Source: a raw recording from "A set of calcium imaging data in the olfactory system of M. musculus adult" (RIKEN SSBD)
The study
In vivo two-photon GCaMP imaging of the adult mouse olfactory system, from sensory neurons to mitral/tufted cells, comparing activity during nasal airflow (natural breathing, artificial sniffing or continuous flow) and during odors at several dilutions.

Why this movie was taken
It is one trial of a concentration series that also includes a blank, acetophenone and other guaiacol dilutions. A tracheotomized mouse is artificially sniffed, one cycle per 0.6 s (inferred). GCaMP3 reports calcium in mitral/tufted cells (dendrites in glomeruli, inferred). Odor: guaiacol 1:8100 (inferred from file label). Stimulus times are not recorded; onset near 55 s is inferred from sampled trials of the series, and no offset is given. Both panels show the same 477 x 24 µm strip, 0.66 µm per pixel. Top: fluorescence, gray. Bottom: dF/F against the 48-53 s mean, blurred 4 µm; black no change, red +30%, yellow +80%, white +150% or more, blue -25%, cyan -50%. 211 frames, 0.104 s apart, each the mean of 3 scans, cover 48.0-69.9 s of a 73 s recording. No motion or bleaching correction, so tissue shifts can mimic signal changes; detector offset was not subtracted.

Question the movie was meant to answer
Does calcium in the strip change over the trial, and if so where, when, in which direction, and with any relation to the sniff cycle or inferred odor period?

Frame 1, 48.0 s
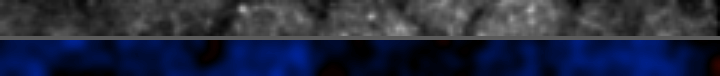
The strip crosses the input layer of the olfactory bulb, where mitral and tufted cells send apical dendrites into glomeruli. Each glomerulus collects axons from sensory neurons that share one odorant receptor. Those axons release glutamate, the tuft depolarizes, and calcium enters through voltage-gated channels and NMDA receptors. GCaMP3 reports that calcium, smoothed over a few hundred milliseconds. Periglomerular and short-axon cells inhibit the same circuit, so a glomerulus can fall as well as rise. Airflow alone can also drive sensory neurons, partly because they are mechanosensitive, so each artificial sniff may pace the bulb without odor. The experiment asks what dilute guaiacol adds to that rhythm.

At 48.0 s, before the inferred odor onset, several rounded, mottled territories, probably glomerular tufts, are separated by dim gaps that may hold vessels or unlabelled juxtaglomerular cells. Calcium is modestly below the 48–53 s mean in several of these territories, most broadly toward both ends of the strip, while much of the middle sits near it. Because that mean spans about eight sniffs, these tufts are probably caught in the trough between sniff-driven inputs. One frame cannot separate that from slow drift or tissue movement; a repeat every 0.6 s would.

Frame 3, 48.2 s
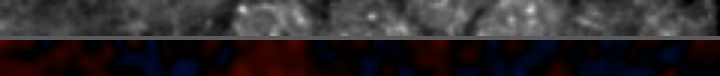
Calcium climbs out of the trough in about 0.2 s, and the glomeruli do not climb equally. The rounded glomerulus with a dim core, left of the strip's middle, goes from about 11% below its mean to 6% above it, climbing steadily over the two steps. Territory at the left end rises just above its mean too, more patchily, while the glomeruli toward the right mostly just return to near baseline.

This is before the inferred odor onset, so airflow is the likeliest drive: an artificial sniff probably excites sensory axons, whose glutamate depolarizes the mitral/tufted tufts. In the dim-core glomerulus the rise fills the tuft and largely stops at its border, as expected if its cells share input from one receptor type. A sideways tissue shift should instead give paired gains and losses along edges, though a focus change remains possible. The rise supports the earlier trough reading, but sniff locking still needs repeats at 0.6 s.

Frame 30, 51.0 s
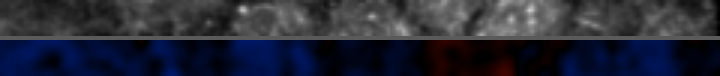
Before the inferred odor onset, calcium in these tufts already beats with a 0.6 s rhythm, so the repeats needed to show sniff locking are here. The left end peaks at 48.3, 48.9, 49.5, 50.1 and 50.6 s and bottoms midway between, swinging about 10–15% from trough to peak. The right end keeps the same beat, as does the dim-core glomerulus, while the glomeruli on either side of the dark cleft swing less. Each artificial sniff therefore probably delivers a pulse of airflow-driven glutamate, to different extents in different glomeruli, and calcium is largely cleared before the next.

A slower change rides on the beat: the dim-core glomerulus falls to about 13% below its mean near 50.4 s, while its right-hand neighbour dips less and slightly later, before both recover. Slow shifts in excitability or periglomerular inhibition could explain this. At 51.0 s both ends are in a sniff trough. Landmarks hold their places to well under a micrometre, which rules out a large sideways shift; small focus changes locked to the sniff remain possible. This rhythm is what any guaiacol response must exceed.

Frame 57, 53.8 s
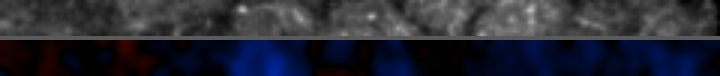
The sniff rhythm continues unbroken, and calcium still returns to its mean without building up. The left end peaks at 51.2, 51.9, 52.5, 53.1 and 53.7 s, and the right end beats with it to within a tenth of a second. Airflow-driven glutamate probably lifts these tufts together once per sniff, followed by clearance and perhaps periglomerular inhibition.

The size of each beat varies. The right end makes a slightly larger rise than usual at 52.4 s, about 9% above its mean and gone by 52.8 s. The dim-core glomerulus reaches 12% at 53.0–53.1 s, then slides down, barely rising with the next sniff, to about 9% below its mean by 53.8 s. The left end is still slightly raised at that moment, but the two peaked together at 53.1 s, so the difference comes from slower drift in the dim-core glomerulus rather than a fixed delay between them. Landmarks hold position, but a focus change could contribute to the size of the beats.

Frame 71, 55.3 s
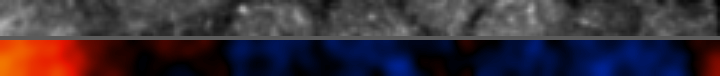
Mitral/tufted tufts at the left end of the strip have switched abruptly from airflow-sized beats to a strong calcium response. This territory sits in an ordinary sniff trough about 7% below its mean at 55.1 s, then jumps to roughly 40–50% above it by 55.3 s, several times any earlier beat. Because the jump comes at the inferred odor onset and starts on the upstroke of a sniff, guaiacol has probably reached sensory neurons whose receptor binds it well, and their glutamate is depolarizing these tufts. The signal falls off over a short distance, and most other glomeruli stay near or modestly below baseline, so the early input is selective. A smaller rise, about 10%, at the extreme right edge may be a second responder. The low middle need not be inhibition, since it dipped nearly as far before odor.

Landmarks hold still, making movement an unlikely cause. Up to the jump the sniff rhythm kept time: the dim-core glomerulus peaked at 54.3 and 54.9 s, one peak per 0.6 s sniff.

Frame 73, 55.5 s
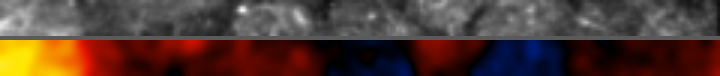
The left-end tufts go on gaining calcium, but the climb is slowing. They average about 65–75% above their mean by 55.4 s and add little by 55.5 s, the peak of this sniff's beat, as the first burst of sensory input ends and GCaMP3 catches up with it. The response drops sharply where this bright territory meets dimmer tissue, so it probably belongs mainly to one strongly guaiacol-driven glomerulus.

Weaker rises follow elsewhere. The territory between the left end and the dim-core glomerulus reaches 15–20%, and the glomerulus just left of the dark cleft about 13%; both exceed anything they did before odor, so guaiacol may be reaching them too. The dim-core glomerulus, at about 11%, and the right end, at about 5%, only match their pre-odor beats, so airflow could explain them. The glomerulus right of the cleft stays 5–9% below its mean while its neighbours rise. That contrast across the cleft argues against a uniform brightness change; lateral inhibition is possible, but weak input would look similar.

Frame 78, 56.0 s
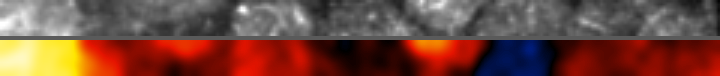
A second sniff's worth of input reaches the left-end tufts and adds to the first. Their calcium sags slightly at 55.6 s, then climbs again to more than 100% above its mean by 56.0 s. The two rises start about 0.5–0.6 s apart, so each sniff probably delivers a fresh pulse of guaiacol-driven glutamate before calcium, or the slow GCaMP3 signal, has decayed.

The territory between the left end and the dim-core glomerulus climbs as well, to about 25–30%. The dim-core glomerulus falls almost to its mean, then rebounds to about 25%, one sniff after its last peak and twice its pre-odor beat. Just left of the dark cleft, part of the glomerulus reaches perhaps 40–50%, far above its earlier swings. Guaiacol therefore probably drives all three on top of airflow. The dim-core and cleft-side glomeruli surge after the left end has begun climbing, consistent with weaker, slower input.

The glomerulus right of the cleft stays 7–9% low throughout while its neighbours rise, which favours lateral inhibition over a brief trough, though lost airflow drive could look similar.

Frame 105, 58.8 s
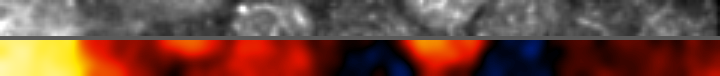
The guaiacol response has settled into a plateau on which every sniff is still written. Left-end calcium swings between about 85% and 115% above its mean in each 0.6 s cycle, and its peaks hold at 113–118%, so adaptation of its sensory input is not yet evident. Just left of the cleft, calcium beats between about 40% and 70%, having reached that height by 56.8 s. The dim-core glomerulus is recruited more slowly, its peaks climbing from 28% to about 42%. The right end beats between about 5% and 25%, and the territory between the left end and the dim-core glomerulus holds 30–40%.

Guaiacol also pulls the glomeruli apart in time. The left end and the dim-core glomerulus peaked together before odor; now the left end leads by about 0.16 s and the glomerulus left of the cleft comes last, some 0.07 s after the dim-core. In other work mitral cells shift earlier in the sniff when odor excites them [PMC7378796], and strong drive should reach threshold sooner, though calcium and GCaMP3 kinetics could add to the spread.

Right of the cleft, calcium recovers from about 7% to 4% below its mean, and its sniff beat is damped, as inhibition or reduced sensory drive would do.

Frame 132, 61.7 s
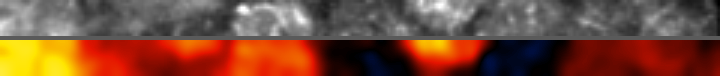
Guaiacol keeps driving these glomeruli sniff by sniff, with only a slight loss at the strongest one. Left-end peaks ease from 113% to 108% above the mean between 58.9 and 61.5 s, and troughs from about 85% to 80%, so adaptation or presynaptic inhibition of the axons is mild. The fall to about 78% by 61.7 s is mostly the ordinary downstroke between sniffs, though it already undercuts the earlier troughs.

The dim-core glomerulus beats between about 20% and 45%, above baseline even at its low points, so weak odor drive fits better than airflow alone. It is still near its trough when the left end peaks, consistent with later excitation within each sniff. Left of the cleft, calcium swings between about 45% and 70%, then makes a smaller peak near 52% at 61.7 s. The right end swings between about 5% and 20%, with one larger beat, 29%, at 61.5 s.

Right of the cleft the suppression has largely lifted, to within 2% of the mean on average, but its sniff beat stays damped. Either fading inhibition or recovering sensory drive would produce that.

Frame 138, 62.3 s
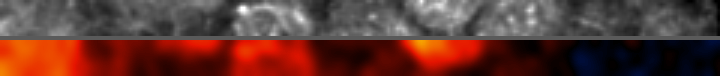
The guaiacol pattern is breaking up: the strongest excitation fades just as quieter glomeruli rebound. Left-end calcium reaches a trough of about 70% at 61.8 s, deeper than the plateau troughs, manages only 75% on the next sniff at 62.0 s, and drops to about 42% by 62.3 s. Right of the cleft, the glomerulus goes from just below its mean at 61.8 s to 11–13% above it at 62.0–62.1 s, its largest rise so far, then eases to about 5%. Tissue between the dim-core and cleft-side glomeruli follows, to about 12%.

Odor is probably leaving, with calcium and GCaMP3 decay outlasting the glutamate input. Release from periglomerular or short-axon-cell inhibition could lift the quieter glomeruli, or returning airflow drive could. A blank trial of this series shows a jump of about 8% in the tissue between those glomeruli near this time, so part of the rebound may come from airflow switching rather than odor.

The right end slips to just below its mean, and the dim-core glomerulus falls from 40% to about 26%. Left of the cleft, calcium dips at 62.0 s but holds near 40%, so drive has not ended uniformly. Bright landmarks barely move.

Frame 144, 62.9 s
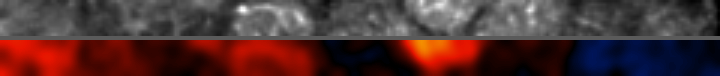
Each sniff still lifts the fading guaiacol response. The left-end tufts, the dim-core glomerulus and the right end share a trough at 62.4 s, rise together to 62.6–62.7 s, then fall again by 62.9 s toward the next trough.

The left-end tufts recover only to about 50% above their mean before dropping to roughly 23%, so a sniff still delivers some glutamate, from residual odor or airflow, but no longer restores the earlier plateau. Waning odor or adapted sensory axons could explain that. The dim-core glomerulus swings between about 18 and 29%, while the right end finishes about 6% below its mean.

Left of the cleft, calcium now runs nearly opposite, high at 62.4 s, near 50%, and lowest at 62.8 s, near 36%. During the plateau it peaked just after the dim-core glomerulus, and its last cycles stretched to about 0.7 s, so its excitation has probably slipped later in the sniff. This argues against a uniform brightness change, though breathing-related focus shifts remain possible. Right of the cleft, calcium stays slightly above baseline, so the earlier suppression has not returned.

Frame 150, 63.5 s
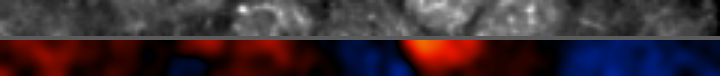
The next sniff cycle follows on time, while guaiacol-driven calcium keeps draining from the left-end tufts. These tufts, the dim-core glomerulus and the right end bottom out together at 63.0 s, 0.6 s after their 62.4 s trough, rise by 63.1–63.2 s and fall again by 63.5 s.

The left-end rebound reaches only about 25%, against 50% one cycle earlier, and ends near 10%. Each sniff therefore probably delivers less glutamate, as residual odor clears or sensory axons adapt. The dim-core glomerulus also falls to about 10%.

Left of the cleft, calcium again runs nearly opposite, peaking near 50% at 63.0 s, bottoming at 27% at 63.4 s and turning up by 63.5 s. That favours glomerulus-specific timing over uniform brightness change, though sniff-linked focus shifts could contribute.

The right end and the tissue between the dim-core and cleft-side glomeruli finish below their means; a sniff trough or renewed inhibition could explain this. Right of the cleft stays near baseline.

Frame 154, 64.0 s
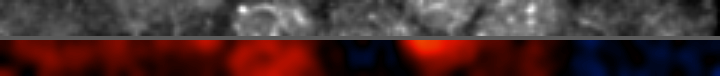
Another sniff cycle arrives on time, but it now barely lifts the left-end tufts. The dim-core glomerulus, the right end and the tissue between the dim-core and cleft-side glomeruli bottom out at 63.6 s, 0.6 s after the previous trough. The dim-core glomerulus then climbs from under 10% to about 20% above its mean, while the other two recover toward baseline.

Left-end calcium hovers around 10%, with at most a slight bump at 63.7 s. The strongest guaiacol responder has thus nearly lost its sniff-linked rise while the dim-core glomerulus keeps its own. That fits odor clearing while airflow, perhaps with residual odor, still drives sensory axons; selective adaptation or inhibition at the left end remains possible, since airflow also moved these tufts before odor.

Left of the cleft, calcium peaks again in the others' trough, near 37%, then eases to about 27%, so its odd timing persists as drive wanes. Right of the cleft rises slightly. The right end's rapid recovery suggests its dip was largely a sniff trough rather than lasting inhibition, though focus shifts could contribute.

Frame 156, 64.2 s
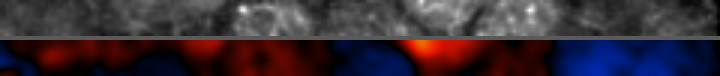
The bulb enters the next trough on schedule, 0.6 s after the one at 63.6 s, so sniff-paced input outlasts most of the guaiacol response. The right end falls fastest, from just under its mean to roughly 11% below. The tissue between the dim-core and cleft-side glomeruli also drops below its mean, and the dim-core glomerulus sinks from about 20% to 10%. Between pulses of sensory glutamate, calcium is probably being cleared, perhaps helped by periglomerular inhibition.

The left-end tufts are now patchy and on average only about 3% above their pre-odor mean, with areas slightly below it, so the strongest guaiacol response has essentially drained away. Left of the cleft, calcium holds near 30% with a small peak at 64.1 s instead of falling with the others. That contrast, with landmarks nearly still, argues against a uniform brightness loss, though sniff-linked focus shifts could still contribute. Right of the cleft, the slight rise eases, without renewed suppression.

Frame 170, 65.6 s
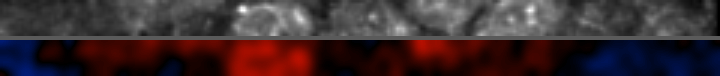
Sniff-paced calcium changes continue after the main guaiacol response. The dim-core glomerulus rises from about 10% to just under 20% above its mean by 64.4 s, sinks to 5% at 64.8 s, recovers by 65.1 s, falls almost to its mean at 65.4 s and rebounds by 65.6 s. Its roughly 0.6 s spacing fits repeated airflow-driven glutamate input, perhaps with residual odor.

Just left of the cleft, calcium declines from about 28% to 15%, as its slower response drains. It is lowest at 64.6 s and climbs back to 23% while its neighbours are in their 64.8 s trough, then stays near 24% through their 65.4 s trough and falls at the next rise. Its excitation therefore still comes at a different point in the sniff from theirs.

Right of the cleft, weak rises now join the common rhythm without suppression returning. The extreme left edge slips about 10% below its pre-odor mean, possibly through adaptation or inhibition. Shared dips could partly reflect focus changes, although landmarks hold position.

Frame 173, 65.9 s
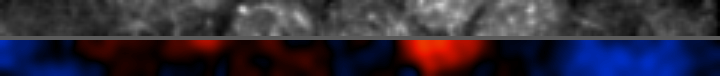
The glomeruli swing into opposite phases again about 0.6 s after the 65.4 s trough, so sniff-paced input still organizes this part of the bulb. The dim-core glomerulus loses calcium steadily, from just under 20% above its mean to near it by 65.9 s. Its right-hand neighbour and the glomerulus right of the cleft slip to or just below baseline, probably as calcium clears between pulses of sensory glutamate.

Just left of the cleft, calcium falls to about 9% at 65.7 s, then climbs to roughly 28% by 65.9 s, confined to that glomerulus. This is larger than its last few beats; later airflow input or lingering weak odor drive would fit.

The right end sinks to about 15% below its mean, slightly deeper than at 64.2 s. Periglomerular inhibition may add to the sniff trough, but slow drift or a focus change could too. The extreme left edge also stays low.

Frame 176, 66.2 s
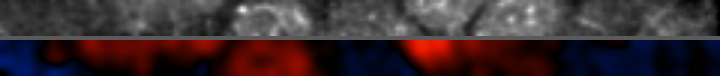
The next sniff cycle arrives on schedule. Calcium in the dim-core glomerulus bottoms out at 66.0 s, 0.6 s after the 65.4 s trough, with patches below its mean, then climbs to about 13% by 66.2 s. Right of the cleft, calcium goes from just below its mean to about 5% above. The right end recovers fastest, from about 15% below to only 3% below. Much of its deep dip was therefore a sniff trough, although its average now sits below the pre-odor level.

Airflow-driven glutamate probably lifts these tufts together. Just left of the cleft, calcium instead peaks near 33% at 66.0 s, then falls, keeping its opposite timing. The tissue between the dim-core and cleft-side glomeruli barely recovers, so the sniff drives glomeruli unequally.

Fine processes at the right end stand out more during the rise. They are probably labelled dendrites, so calcium alone could brighten them, but a sniff-linked focus change is not excluded.

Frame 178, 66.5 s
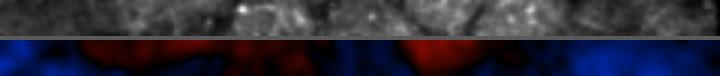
Calcium falls back across the strip as the 66.2 s pulse wears off, heading toward the trough expected near 66.6 s. The dim-core glomerulus drops from about 13% above its mean to 4%, patchily. Right of the cleft, calcium slips from about 5% above to just below baseline. The right end returns to roughly 11% below, losing most of what it had just gained. With little glutamate arriving between sniffs, calcium is probably cleared from the tufts, perhaps with help from periglomerular inhibition.

Just left of the cleft, calcium also falls, from about 22% to 12%. It has been sinking since its own 66.0 s peak, so this is still the tail of its late beat rather than a move into step with its neighbours. Its drive may be waning along with the odor response.

The fine process at the right end dims with the signal there, as a labelled dendrite would, though a sniff-linked focus change may exaggerate the swing.

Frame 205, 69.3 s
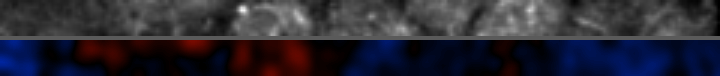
The bulb has nearly returned to airflow-sized beats, as the last clear guaiacol response drains away. Just left of the cleft, calcium makes a small peak of 17% at 66.7 s, close to the others' trough, then weaker ones below 10%, and sits near its mean from about 68.2 s. Its late drive has probably faded with the odor.

The dim-core glomerulus keeps the 0.6 s rhythm in every cycle, with peaks of only 5–12% and troughs down to about 6% below its mean, much as before odor, so airflow-driven glutamate is probably enough to explain it.

The two ends beat around lowered levels. The right end swings between about 5% and 16% below its mean, and the left end between roughly 5% and 13% below, its extreme edge lower still. The left-end loss is larger than in a blank trial of this series, where calcium stays within a few percent, so general bleaching is an unlikely cause; weaker drive after strong excitation, lingering inhibition or a calcium-dependent current would fit. Slow drift remains possible, especially at the right end.

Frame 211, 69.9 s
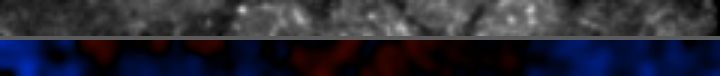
The sniff rhythm outlasts the guaiacol response through the end of the movie. Calcium in the dim-core glomerulus drops from about 7% above its mean at 69.3 s to 8% below by 69.6 s, and most of the strip falls with it. This trough is 3.6 s, or six sniffs, after the one at 66.0 s, so airflow-driven glutamate still probably paces these tufts. The right end deepens to about 16% below, then recovers to 7% below by 69.9 s, so a sniff swing rides on a lowered level there.

Just left of the cleft, calcium rises to only about 4% at 69.6–69.7 s. It comes in the others' trough, but it is no bigger than the swings this glomerulus made before odor, so it is weak evidence for any lasting late drive.

The final recovery is uneven: the dim-core glomerulus regains calcium mainly on its right side, while its right-hand neighbour edges above its mean. The extreme left edge stays about 13% low, consistent with suppression or adaptation that follows the strong response, or with uncorrected drift.

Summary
Sensory axons sharing one odorant receptor release glutamate onto mitral/tufted tufts in a glomerulus, while local interneurons can suppress it; GCaMP3 reports the resulting calcium, slowly. From 48 to 55.1 s, calcium beat once every 0.60 s, by 10–15% at both ends and in the dim-core glomerulus, so airflow alone probably paces these tufts. At 55.3 s the left-end tufts responded abruptly, and from 56 to 61.5 s each sniff swung them between about 80% and 118% above their mean. Left of the cleft, calcium beat between about 40 and 70%; the dim-core glomerulus rose more slowly to peaks near 45%, and the territory between it and the left end held 30–40%. Right of the cleft, calcium fell about 7% for the first 1.5 s, recovered during the odor and rebounded at 62 s. Left-end calcium fell quickly after 61.7 s and reached baseline by 64.2 s, probably through odor clearance, with adaptation or inhibition possible. The response left of the cleft lasted until about 68 s. The sniff rhythm continued to 69.9 s.

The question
Answered for whether, where and when; causes remain open. Strong excitation appears at the left end (55.3–62 s), with weaker excitation left of the cleft, in the dim-core glomerulus, in the territory beside it and at the right end, and brief mild suppression right of the cleft. The 55.5 s frame shows the selective onset, 62.9 s the uneven decay and 65.6 s the loss of the left-end response. The blank trial lacks the left-end and cleft-side responses, and guaiacol 1:2700 repeats the pattern, so guaiacol is the likely cause, given the file labels. The blank does show smaller changes in the same period (up to about 11% beside the dim-core glomerulus, and a fall at the right end), so airflow switching probably contributes there. Calcium follows the 0.60 s sniff cycle before, during and after odor, in the blank too. Landmarks shift sideways by less than about 0.15 µm; focus changes are not excluded. The left end finishes about 10% low here and similarly low at 1:2700 but not in the blank, which argues against general bleaching; the low right end repeats less well.

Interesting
1. Guaiacol spreads the glomeruli in time. The left end and the dim-core glomerulus peak together before odor, but the left end leads by about 0.16 s during it and the glomerulus left of the cleft comes last. The same lead appears at 1:2700 and hardly in the blank. Mitral cells elsewhere shift earlier when odor excites them [PMC7378796]. Confidence in the timing is high, in the cause moderate, because drive strength and GCaMP3 kinetics also move a peak. Recorded sniffs with a faster indicator or voltage imaging would test it.

2. The weaker responder lasts longer and changes phase. Left of the cleft, calcium is still near 30% when the left end reaches baseline, and after about 62 s it peaks in its neighbours' troughs until the response is nearly gone. It also does so at 1:2700. Its cycles stretched to about 0.7 s near the change, suggesting a slip to later in the sniff; slow odor clearance or inhibition could cause it. Imaging axon calcium or glutamate release with recorded odor timing would separate these.

3. Suppression right of the cleft is brief, about 7% for 1.5 s, comes with a damped sniff beat, and ends in a rebound of 11–13% at 62 s. It repeats at 1:2700 and is absent in the blank. Suppressed mitral/tufted glomeruli grow with overall excitation in other work [PMC11908152], which fits lateral inhibition, but reduced sensory drive remains possible. Confidence in inhibition is low to moderate. Axon imaging with local blockade of GABA receptors would distinguish them.

